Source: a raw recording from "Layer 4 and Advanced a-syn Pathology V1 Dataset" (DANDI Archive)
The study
Alpha-synuclein preformed fibrils, which seed Lewy-like aggregates, were injected into mouse primary visual cortex (V1), and neuronal calcium was imaged there in vivo months later. The files do not say whether this mouse received fibrils or was a control.

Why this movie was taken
It is one of many runs collected to follow V1 activity after injection; this one is at 4 months, in a live Scnn1a-Cre:GCaMP8s mouse. The run is labelled DG, read as drifting gratings; stimulus times are not stored. GCaMP8s, mainly in layer 4 excitatory neurons, brightens when they fire; it does not label aggregates. Left: two-photon fluorescence at fixed contrast. Right: rise above baseline (dF/F, 0 to +79%) in the same field, against each pixel's 30th percentile in this clip; fine speckle is noise and embossed edges are tissue motion. The clip is a 59.6 s excerpt (raw frames 343-942 of 1500, recorded at 10 Hz), four averaged per frame, about 0.4 s apart, so fast events are blurred. Frames are rigidly aligned and smoothed; bleaching is not corrected. Scale is not recorded; the view may be rotated or mirrored.

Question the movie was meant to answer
Which cells or regions in this field change in calcium signal during the run, if any, when, and are the changes shared or separate?

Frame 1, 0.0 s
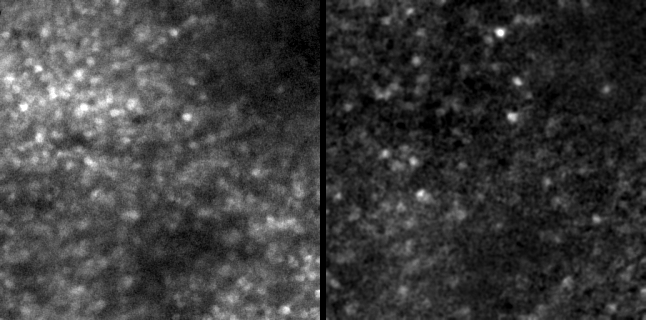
The tissue is primary visual cortex of a living mouse, where layer 4 excitatory neurons receive visual input from the thalamus and pass it on, mainly to layer 2/3. When these neurons fire, calcium enters through voltage-gated channels and binds GCaMP8s, so a brief burst appears as a brightening that outlasts the spikes. Drifting gratings, if this run used them, should recruit neurons tuned to the direction shown; in mouse V1 such neurons are typically intermingled, so an active subset would be scattered. The study asks whether synuclein pathology alters this activity, but aggregates are unlabelled and this mouse's treatment is unknown.

At this moment the population is sparsely active. Many small, soma-sized spots carry the sensor, densest in one bright zone, yet only about half a dozen stand clearly above their own baseline. They are dispersed, including a loose group of neighbours below the bright zone and a few cells along the edge of the dim region. Several brightly labelled cells show little rise, so resting fluorescence is not a guide to firing. The dim region probably reflects vessel shadow, weaker expression or a different depth, rather than silent neurons. A faint, diffuse elevation in the lower part could be neuropil activity, but one frame cannot separate that from slow drift.

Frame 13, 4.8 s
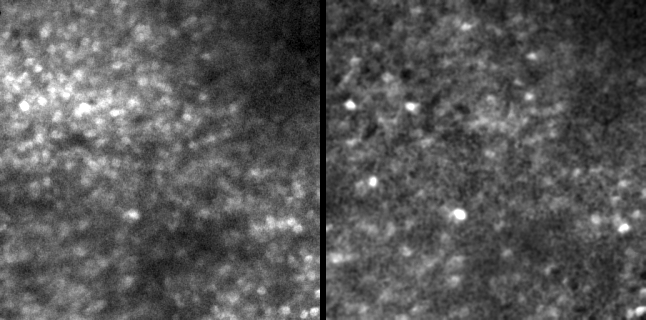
The active set has turned over almost completely, as neurons fire in separate, overlapping episodes. The cells along the edge of the dim region, including a second neighbour that joined at about 0.8-1.6 s, faded first; the isolated cell below them lasted until about 4 s. A pair of neighbours in the lower field rose together by 1.6 s and stayed up until about 4 s. One cell beside the lower-field dark patch, already moderately raised at about 1 s, dimmed by 2.8 s, jumped by 3.2 s and is still high, so it probably fired in two bouts. GCaMP8s fluorescence halves in about 0.2 s in mouse brain (PMC10060165), so these plateaus probably reflect repeated spiking. Changing stimulus drive could produce such a handover, but so could spontaneous activity.

The diffuse elevation rose, had almost vanished by 2.8 s and returned broadly at 4.8 s, so slow drift alone does not explain it. Shared neuropil activity is possible, but a slight change in tissue texture and dark gaps in the bright zone suggest some movement, making the new rises there less certain.

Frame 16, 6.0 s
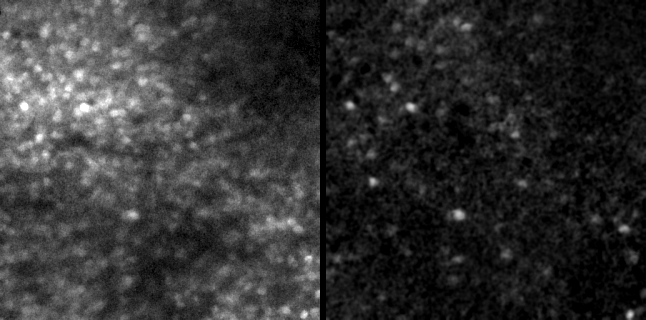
The population is quieting together, while much the same small set of neurons stays active. The diffuse elevation holds through 5.2 s, then falls sharply and is almost gone by 6.0 s. The two strong cells in the bright zone, the one below it, the cell beside the dark patch and one near the far edge all dim over the same period but still stand above their surroundings. Part of their apparent fall is the loss of this shared background, so their own firing has probably eased rather than stopped. Two briefer cells near the dim region drop out, one by 5.2 s and the other by 6.0 s.

A sub-second collapse fits GCaMP8s decaying after a common input to dendrites and axons wanes, perhaps with a stimulus change or a shift in brain state. Stray light is less likely, since it should raise dF/F most in the dim region, which was least raised. Movement in depth remains possible.

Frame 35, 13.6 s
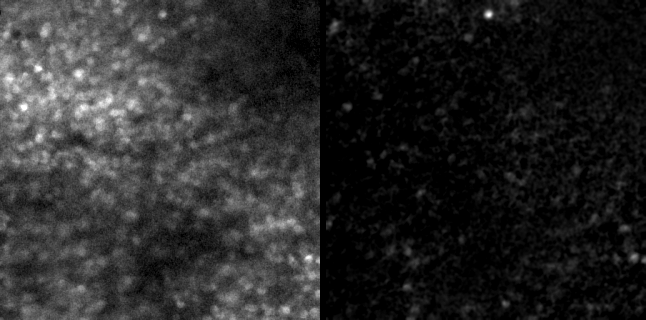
The active subset gives way to a new one, then activity thins to a few neurons. By 7.2 s most cells active at 6.0 s have dimmed; the one beside the lower-field dark patch dims by 6.8 s, rebounds by about 8 s and is still raised at 9.6 s. By 8.4 s a lower-field neuron and one near the dim region are both raised, and both stay up at 9.6 s. Another neuron by the dim region begins rising by 12.4 s and dominates at 13.6 s. These staggered single-cell episodes probably reflect separate bouts of spiking.

A broad signal also bottoms at 6.8 s, returns by 8.8-9.6 s, falls below baseline almost everywhere by 11.2 s, returns weakly near 13 s and collapses again. Its crests, near 1.2, 5, 9 and 13 s, are about 4 s apart. Such even pacing suggests a stimulus; one published V1 protocol alternates 2 s of grey with 2 s of grating (PMC10060165). From 9.6 to 11.2 s the signal falls by roughly a quarter in both the bright zone and the dim region, so it scales with local fluorescence. Light added evenly would dominate in the dim region, so waning neuropil and out-of-focus cell activity fits better.

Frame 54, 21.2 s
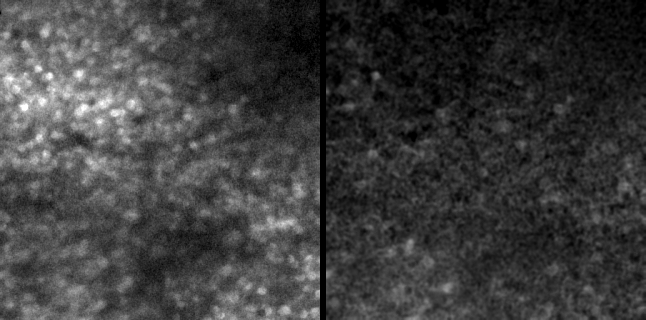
The layer 4 population recruits another scattered subset, then thins to a few neurons beneath a broad, weakly structured rise. The neuron by the dim region that dominated at 13.6 s falls by 15.6 s, recovers at 16.8 s as the shared signal returns, then is faint by 18.8 s and nearly gone by 20.0 s. That second peak probably reflects renewed drive and spiking, since one burst should decay faster. Meanwhile several dispersed cells are up at 16.0 s, including two neighbours below the bright zone that fade by 17.6 s as a lower-field cluster strengthens. Overlapping but unequal episodes suggest partly shared drive.

Most of the field falls below baseline at 18.8 and 20.0 s, yet a few lower-field cells still stand out, so their firing probably continued. By 21.2 s the diffuse signal returns, strongest in the lower field and weakest in the dim corner. This crest follows one near 17 s, keeping the roughly 4 s spacing, which again suggests a regular stimulus. The tissue texture stays in place through the rise, so neuropil activity fits better than movement in depth, though few compact cells rise with it.

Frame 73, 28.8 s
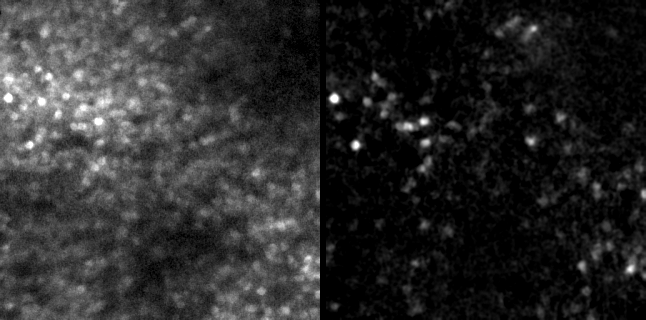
The layer 4 population passes through two bouts with largely different active members, then becomes its most strongly recruited of this stretch while the shared signal stays low. The diffuse rise fades outside the bright zone by 22.4 s. Scattered neurons come up by 23.6 s, and by 24.8 s several stand out below the bright zone. One lower cell is already rising at 23.6 s, peaks near 24.8 s and is weak by 26.4 s; the strongest cell there at 24.8 s is gone by 27.6 s.

A second set then takes over: a cell at the bright zone's outer edge is strong at 27.6 s and a neighbour climbs by 28.8 s, alongside others by the dark patch, the dim region and the far lower corner. This staggered recruitment probably reflects partly shared input, sensory or spontaneous, reaching different neurons. Because the background is low, leaked neuropil signal cannot easily explain these compact rises. Elongated shapes at 26.4-27.6 s suggest motion, so a depth shift may contribute to the newly bright cells.

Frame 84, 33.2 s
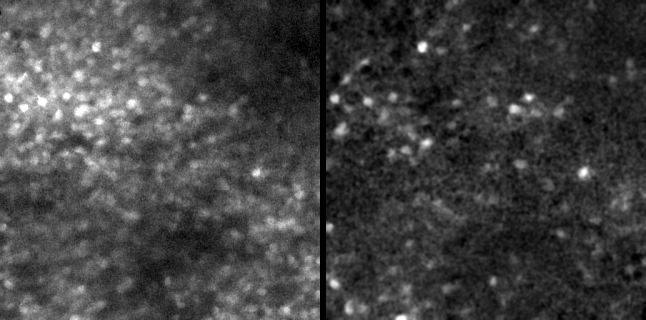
The active layer 4 subset holds through a field-wide dip, then largely hands over to another. The neurons up at 28.8 s stay raised through 30.4 s, joined by one in the far lower corner. At 31.2 s almost the whole field drops, the dim region included, yet the same cells remain as faint peaks. They probably did not all stop firing together. Raw fluorescence falls by about 15-28% across regions, most in absolute terms where labelling is bright, so loss of shared neuropil signal fits better than removal of an even light.

Most of that set is gone by 32.4 s, but the neuron beside the bright zone's dark patch falls and peaks again by 32.8 s, and one in the outer field, rising since 29.6 s, is strongest at 33.2 s. New members include a cell on the upper side of the bright zone, a ring at 32.4 s (sensor in cytoplasm around the nucleus) and intense at 33.2 s, and neighbours by the dim region. These appear as the broad signal returns, about 4 s after its weak crest near 30 s, so a common periodic input probably recruits them, each with its own spiking. The tissue texture is unchanged at 32.4 s, so refocusing explains their onset poorly.

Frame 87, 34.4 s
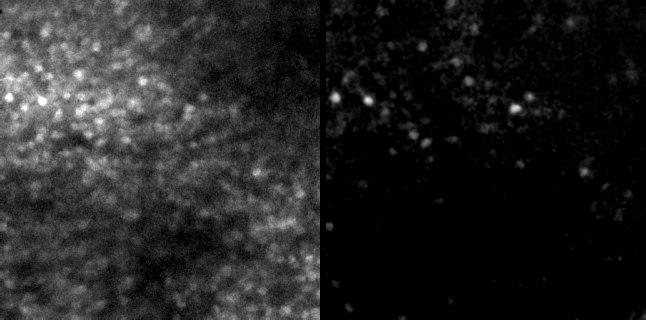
The layer 4 population is thinning to a few neurons, mostly in and around the bright zone, as the shared signal drains away. The diffuse rise falls progressively over about a second, leaving most of the lower field below baseline by 34.4 s. The upper field, dim region included, keeps faint residual signal, so a uniform loss of light fits poorly; waning neuropil input or a tilt in depth is more likely.

Individual neurons follow different courses. The intense cell on the upper side of the bright zone, the outer-field cell and those along the lower edge fade, probably as their spiking eases, though background loss exaggerates the fall. One neuron by the dim region instead peaks at 34.0 s and stays high while its neighbour fades. Two bright-zone cells dip, then rebound at 34.4 s against the falling background. New bursts best explain that rebound, although a small depth shift could also bring both back into focus.

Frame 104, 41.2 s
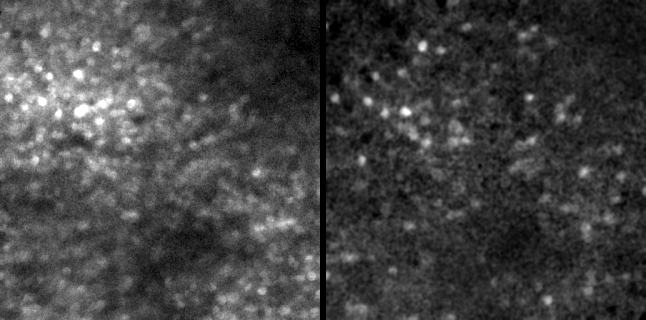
The layer 4 population narrows to a compact group of strongly active neurons, then hands over to a more scattered set. By 35.6 s the neuron by the dim region has nearly faded, while a cell above the bright-zone pair and a cluster at the zone's lower edge, near the dark patch, have come up. Two bright-zone neurons and one in the cluster are intense by 36.8 s; a cluster neighbour catches up by 37.6 s. These offsets and different partners suggest separate spiking bouts on partly shared drive. A small tissue displacement at 35.6-36.4 s makes the exact onsets less certain, but the cells stay intense after the texture recovers at 37.2 s.

Nearly everything drops at 38.8 s, but the same four cells persist as faint peaks and are still raised at 40.0 s, so they probably kept firing or decayed slowly.

Two outer-field cells are up at 40.0 s and have faded by 41.2 s. Meanwhile an upper bright-zone neuron strengthens and others join, including one just above the dark patch, as a broad signal returns. The tissue shows no clear shift at 41.2 s, and the return keeps the roughly 4 s spacing, so periodic neuropil input fits better than motion.

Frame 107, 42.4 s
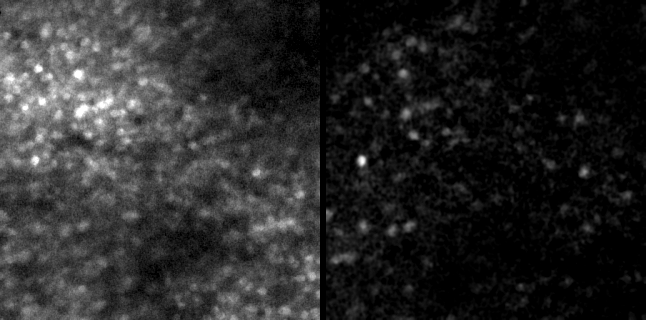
A single layer 4 neuron at the bright zone's lower edge fires strongly just as the shared signal collapses. It had a smaller bout at 41.2 s and was fading at 42.0 s; within one 0.4 s step its dF/F then roughly doubles, from about 39 to 76%, and its raw fluorescence rises too. An abrupt second burst fits best; neither leaked neuropil signal nor a field-wide light change could brighten one cell while its surroundings darken, and the surrounding texture stays in place.

The rest of the subset turns over gradually. The upper bright-zone neuron that led at 41.2 s fades steadily, and the one just above the dark patch holds until 41.6 s before dimming. A cell between them strengthens by 42.0 s, and the outer-field neuron is also strongest then; both persist faintly, so their spiking probably outlasted or followed that of the others.

The diffuse rise spreads at 41.6 s, then drops sharply by 42.4 s, dim region included. With no sign of a focus change, waning neuropil and out-of-focus activity is the likelier cause. A few lower-field cells emerge faintly against this lower background, so they are weak evidence of new firing.

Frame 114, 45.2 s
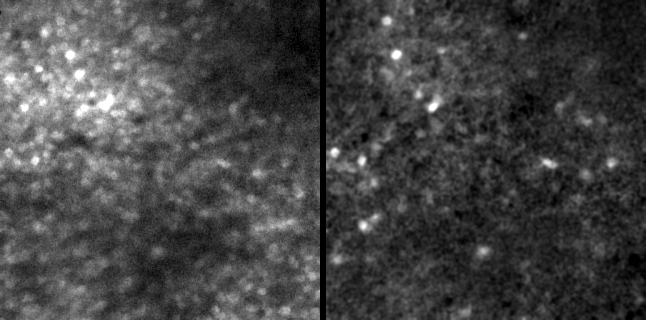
Layer 4 recruits a new, scattered subset while one neuron from the last bout keeps firing. The neuron at the bright zone's lower edge stands nearly alone at 43.2 s, then loses contrast slowly but is still raised at 45.2 s. Nearly three seconds is long for one GCaMP8s transient, so it probably kept spiking, and its persistence weakens the refocusing explanation.

A bright-zone neuron emerges by 44.0 s and is intense by 44.4 s, alongside a neighbour below the lower-edge cell and a lower-field pair. All persist when the background vanishes at 44.8 s, supporting real spiking. By 45.2 s that neighbour has faded, while an upper bright-zone neuron jumps and several outer cells join, again suggesting partly shared drive with separate bouts.

The shared signal returns, vanishes and returns within about two seconds, faster than the roughly 4 s pacing seen so far. The tissue keeps its alignment through this, and raw fluorescence regains about a quarter in bright and dim regions alike between 44.8 and 45.2 s. That argues against movement or evenly added light and suggests neuropil input, perhaps with brief arousal fluctuations on top of a regular drive. The elongated outer-field cell remains less certain, having only just appeared with this rise.

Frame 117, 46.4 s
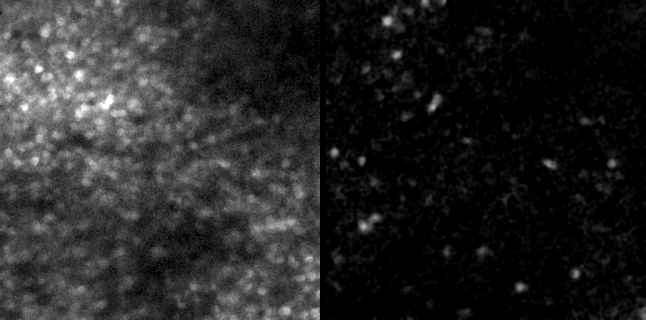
The layer 4 subset persists while its shared background drains away, and a few new members join. The diffuse rise falls sharply by 45.6 s and is almost absent by 46.4 s. The dim region loses a similar fraction of its fluorescence to the bright zone, just under a fifth, while the tissue texture stays in place, so waning neuropil and out-of-focus activity can account for it without a change of light or focus.

The upper bright-zone neuron stays intense through 45.6 s, then dims, probably as its spiking eases. Deeper in the zone, the neuron that came up at 44.4 s fades until its adjoining partner nearly matches it, suggesting the two are driven separately, although slight movement could shift signal between them. The separate lower-edge neuron from 42.4 s weakens further but is still raised. A neuron near the upper edge dips and recovers slightly by 46.0 s.

Two lower-field cells stand out by 46.0 s, one already faint at 45.6 s, as an established neighbour weakens. Rising against a falling background favours new spiking, with refocusing still possible. The elongated outer-field cell also survives the collapse, making its rise more credible.

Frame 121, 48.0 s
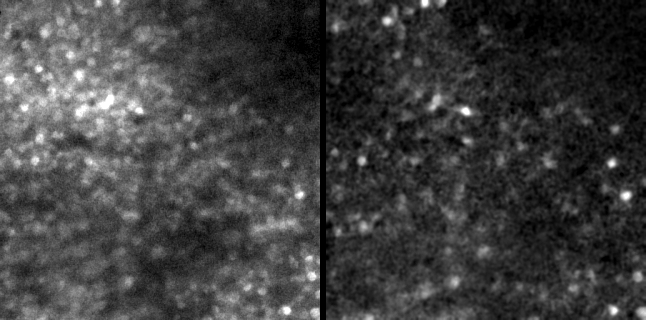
Layer 4 hands activity toward a new, scattered set of neurons before the shared signal returns. A far lower-corner neuron jumps by 46.8 s, when the lower-field background is low, and stays strong through 47.6 s. A cell just below the dark patch comes up with it while its surroundings are still at baseline, so leaked neuropil signal cannot explain its onset. By 48.0 s it has dimmed slightly at most and loses contrast mainly because its surroundings brighten; its spiking may have eased, but it has not clearly ended.

An outer-field neuron climbs from 47.2 s to become intense at 48.0 s as an established neighbour strengthens, suggesting separate bouts on partly shared drive. One at the bright zone's lower edge is modest at 47.6 s, then jumps, though a slight texture change leaves motion possible. The elongated outer-field cell fades. The older lower-edge neuron from 42.4 s brightens again with the shared rise, so it is probably being driven once more.

The diffuse rise builds first in the lower field, spreading upward by 48.0 s and staying weakest in the dim corner. A uniform light change fits this poorly; regional neuropil recruitment fits better, with a tilted depth shift still possible here.

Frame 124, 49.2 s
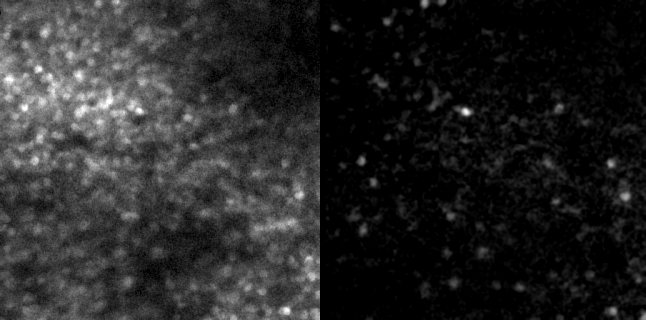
The layer 4 subset mostly persists while its shared background drains away, and two more neurons join. The neuron at the bright zone's lower edge stays intense through 49.2 s, so it probably kept spiking after its jump; brief motion, which I left open at 48.0 s, now explains it less well.

A neuron by the dim region emerges by 48.8 s and strengthens at 49.2 s, in raw fluorescence too, while a lower-field neuron beside an established one follows a similar course. Both rise against a falling background, favouring new spiking over leaked neuropil signal, though refocusing is possible. Other lower-field cells and the two outer-field neurons dim but remain distinct, so their firing probably eased rather than stopped.

The diffuse rise weakens slightly until 48.8 s, then collapses within one step, dim region included, leaving a faint residue in the middle and outer field. Waning neuropil input, changing light or a depth shift could contribute.

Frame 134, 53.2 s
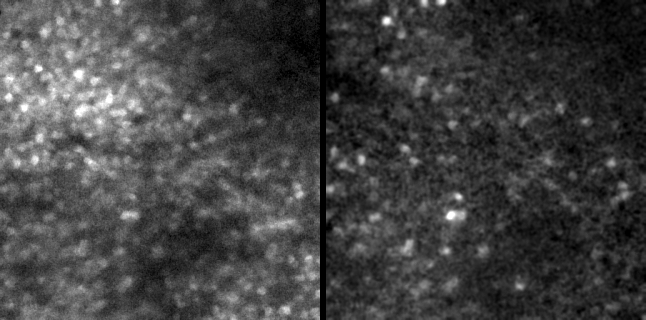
Layer 4 activity passes through a field-wide low, then a new scattered set takes over. The neuron at the bright zone's lower edge fades through 50.4 s, reappears weakly and is lost by 53.2 s, so its bout has probably ended. At 50.4 s nearly everything drops by a similar fraction, the dim region included, while the tissue texture is unchanged, as expected if shared neuropil activity subsides.

A neuron near the upper edge of the field is intense by 51.2 s and stays high through 53.2 s, outlasting a single brief transient and suggesting repeated spiking. Outer-field neurons strengthen by 52.0 s, including a close partner of an established cell that is also visible in raw fluorescence, then ease. In the lower field, an adjoining pair rises modestly by 52.0 s; one member is intense by 53.2 s, and a neighbour just above appears. Their raw fluorescence brightens too, favouring a local burst on shared drive.

The diffuse rise again starts in the lower field before spreading everywhere, the dim region included, and the tissue stays in place as it does so. That repeated order fits regional neuropil recruitment, perhaps because different parts of the field are driven at slightly different times, better than a recurring depth shift.

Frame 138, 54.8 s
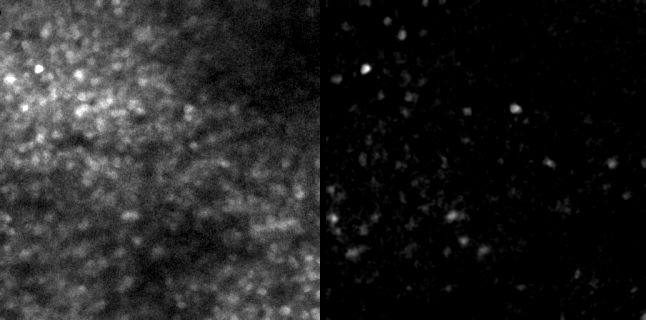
Layer 4 hands activity from the lower-field burst to separate neurons in the bright zone and by the dim region, while the shared signal drains away. The adjoining lower-field pair dims progressively from 53.6 s, with its stronger member still raised at 54.8 s, and the neighbour just above fades faster. Their unequal decline suggests spiking eased at different times, though background loss deepens it. The neuron near the upper edge holds until 53.6 s, then weakens.

A bright-zone neuron and one bordering the dim region both emerge at 54.0 s, strengthen by 54.4 s and remain up at 54.8 s. The bright-zone cell also intensifies in raw fluorescence, so new spiking fits better than leaked neuropil signal; refocusing remains possible.

The diffuse rise leaves the dim corner and outer lower field first, lingers around the bright zone at 54.4 s, then collapses. That uneven retreat fits waning neuropil input or a tilted depth shift better than uniform light loss.

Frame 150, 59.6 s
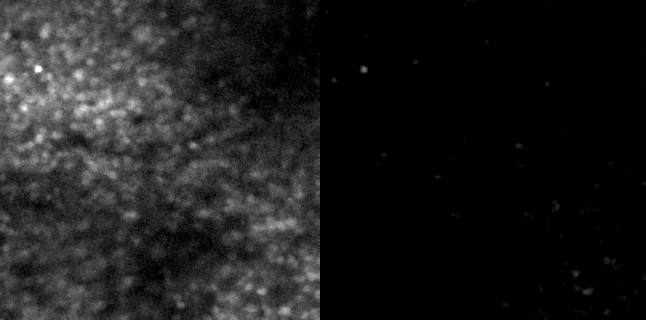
Layer 4 passes through one last bout, with neurons joining in turn, and then nearly the whole field falls below baseline. A neuron beside the dark patch jumps by 55.2 s. At 56.0 s both members of the adjoining lower-field pair brighten together again, about 3 s after their last burst, so they probably share an input despite their unequal decline before. A far lower-corner neuron and another lower-field one are intense at 56.4 s, both also in raw fluorescence, and ease as a cluster at the bright zone's lower edge peaks at 57.2 s. Different onsets and decays suggest separate spiking on partly shared drive. The bright-zone neuron from 54.0 s strengthens again at 57.2-58.0 s and, still faintly raised at 59.6 s, outlasts them all, so it probably fired repeatedly.

The diffuse rise jumps at 56.0 s, stronger in the lower field than in the bright zone, which crests last at 57.2 s; all have collapsed by 58.8 s. That keeps the lower-field-first order and the roughly 4 s spacing. At 59.6 s the tissue texture matches the rest of the clip, so the final low needs no depth shift and probably reflects the same shared activity subsiding. Overall, compact cells change separately upon a shared, rhythmic swing.

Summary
Layer 4 excitatory neurons in V1 relay thalamic input, mainly to layer 2/3; spiking admits calcium, which brightens GCaMP8s. Over 59.6 s, small, scattered subsets became active in overlapping episodes while most labelled cells changed little. The early set near the dim region (0 s) had been replaced by 4.8 s. One neuron there dominated at 13.6 s, peaked again at 16.8 s and faded by about 20 s. Recruitment strengthened by 28.8 s, concentrated in bright-zone cells around 36-38 s, then became more dispersed at 41.2 s. One lower-edge neuron jumped at 42.4 s and stayed above its surroundings until about 54 s. Outer-field and lower-corner cells were prominent at 48.0 s, a lower-field pair at 53.2 and again at 56.0 s, and further subsets at 55.2-57.2 s.

A diffuse signal rose and collapsed about every 4 s throughout, and nearly the whole field was below baseline at 59.6 s. The rhythm probably reflects repeated gratings driving neuropil and many out-of-focus cells, though stimulus times are needed to prove it.

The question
The movie largely answers this: there are both shared and separate changes. The shared change is a field-wide swing with a 4.0 s period, cresting near 1, 5, 9, 13, 17, 21 s and onward to 57 s, from about 10% below the clip's median to 9% above it on average. It scales roughly with local fluorescence, so evenly added light cannot be its main cause, and tissue position does not follow it, so motion is a poor general explanation. The same period is clear in grating-labelled runs from two other mice, weaker in two other runs from this mouse, and absent in the one spontaneous run compared. Separate changes ride on it: the active sets at 0, 41.2 and 48.0 s differ markedly. In the strongest case the lower-edge neuron jumps at 42.4 s as its surroundings darken; a cell below the dark patch likewise rises at 46.8 s over a flat background. About 60% of compact-cell onsets fall in the first 40% of each 4 s cycle, the rising and cresting phase, so individual cells are probably paced by the same drive. The movie does not show tuning to direction, nor any effect of synuclein, since treatment is unknown.

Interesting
First, some neurons stay raised for seconds and brighten again with successive shared crests, as the lower-edge cell does at 42.8, 45.2, 48.0 and 52.8 s. GCaMP8s halves in about 0.2 s in mouse brain (PMC10060165), so renewed spiking is likelier than slow calcium clearance. I am confident of the persistence, less of its cause. Unaveraged traces, spike inference and targeted electrical recording would test it.

Second, closely adjoining neurons can follow unequal courses and still share bursts: the lower-field pair declines unequally at 53.2-54.8 s, then brightens together at 56.0 s. Part of the subset active at 24-26 s also returns at 56-58 s, as it might if a stimulus recurred. Confidence is moderate, because motion could shift signal between neighbours and one recurrence could be chance. Neuropil-subtracted traces aligned to stimulus direction would help.

Third, the shared swing is spatially ordered: the lower field crests with or up to about a second before the bright zone in most cycles. In layer 2/3, neuropil responds to gratings more reliably than single cells do (PMC5519560), so a visual neuropil response fits the rhythm, and the offsets could reflect different retinotopic timing. Confidence is good that the swing is paced, moderate that it is neural, and low for the retinotopic reading; laser fluctuation, brain state and, around 28-30, 36 and 48 s, slight tissue movement may add to it. The stimulus log, running and pupil recording, and a calcium-insensitive red marker would separate these.

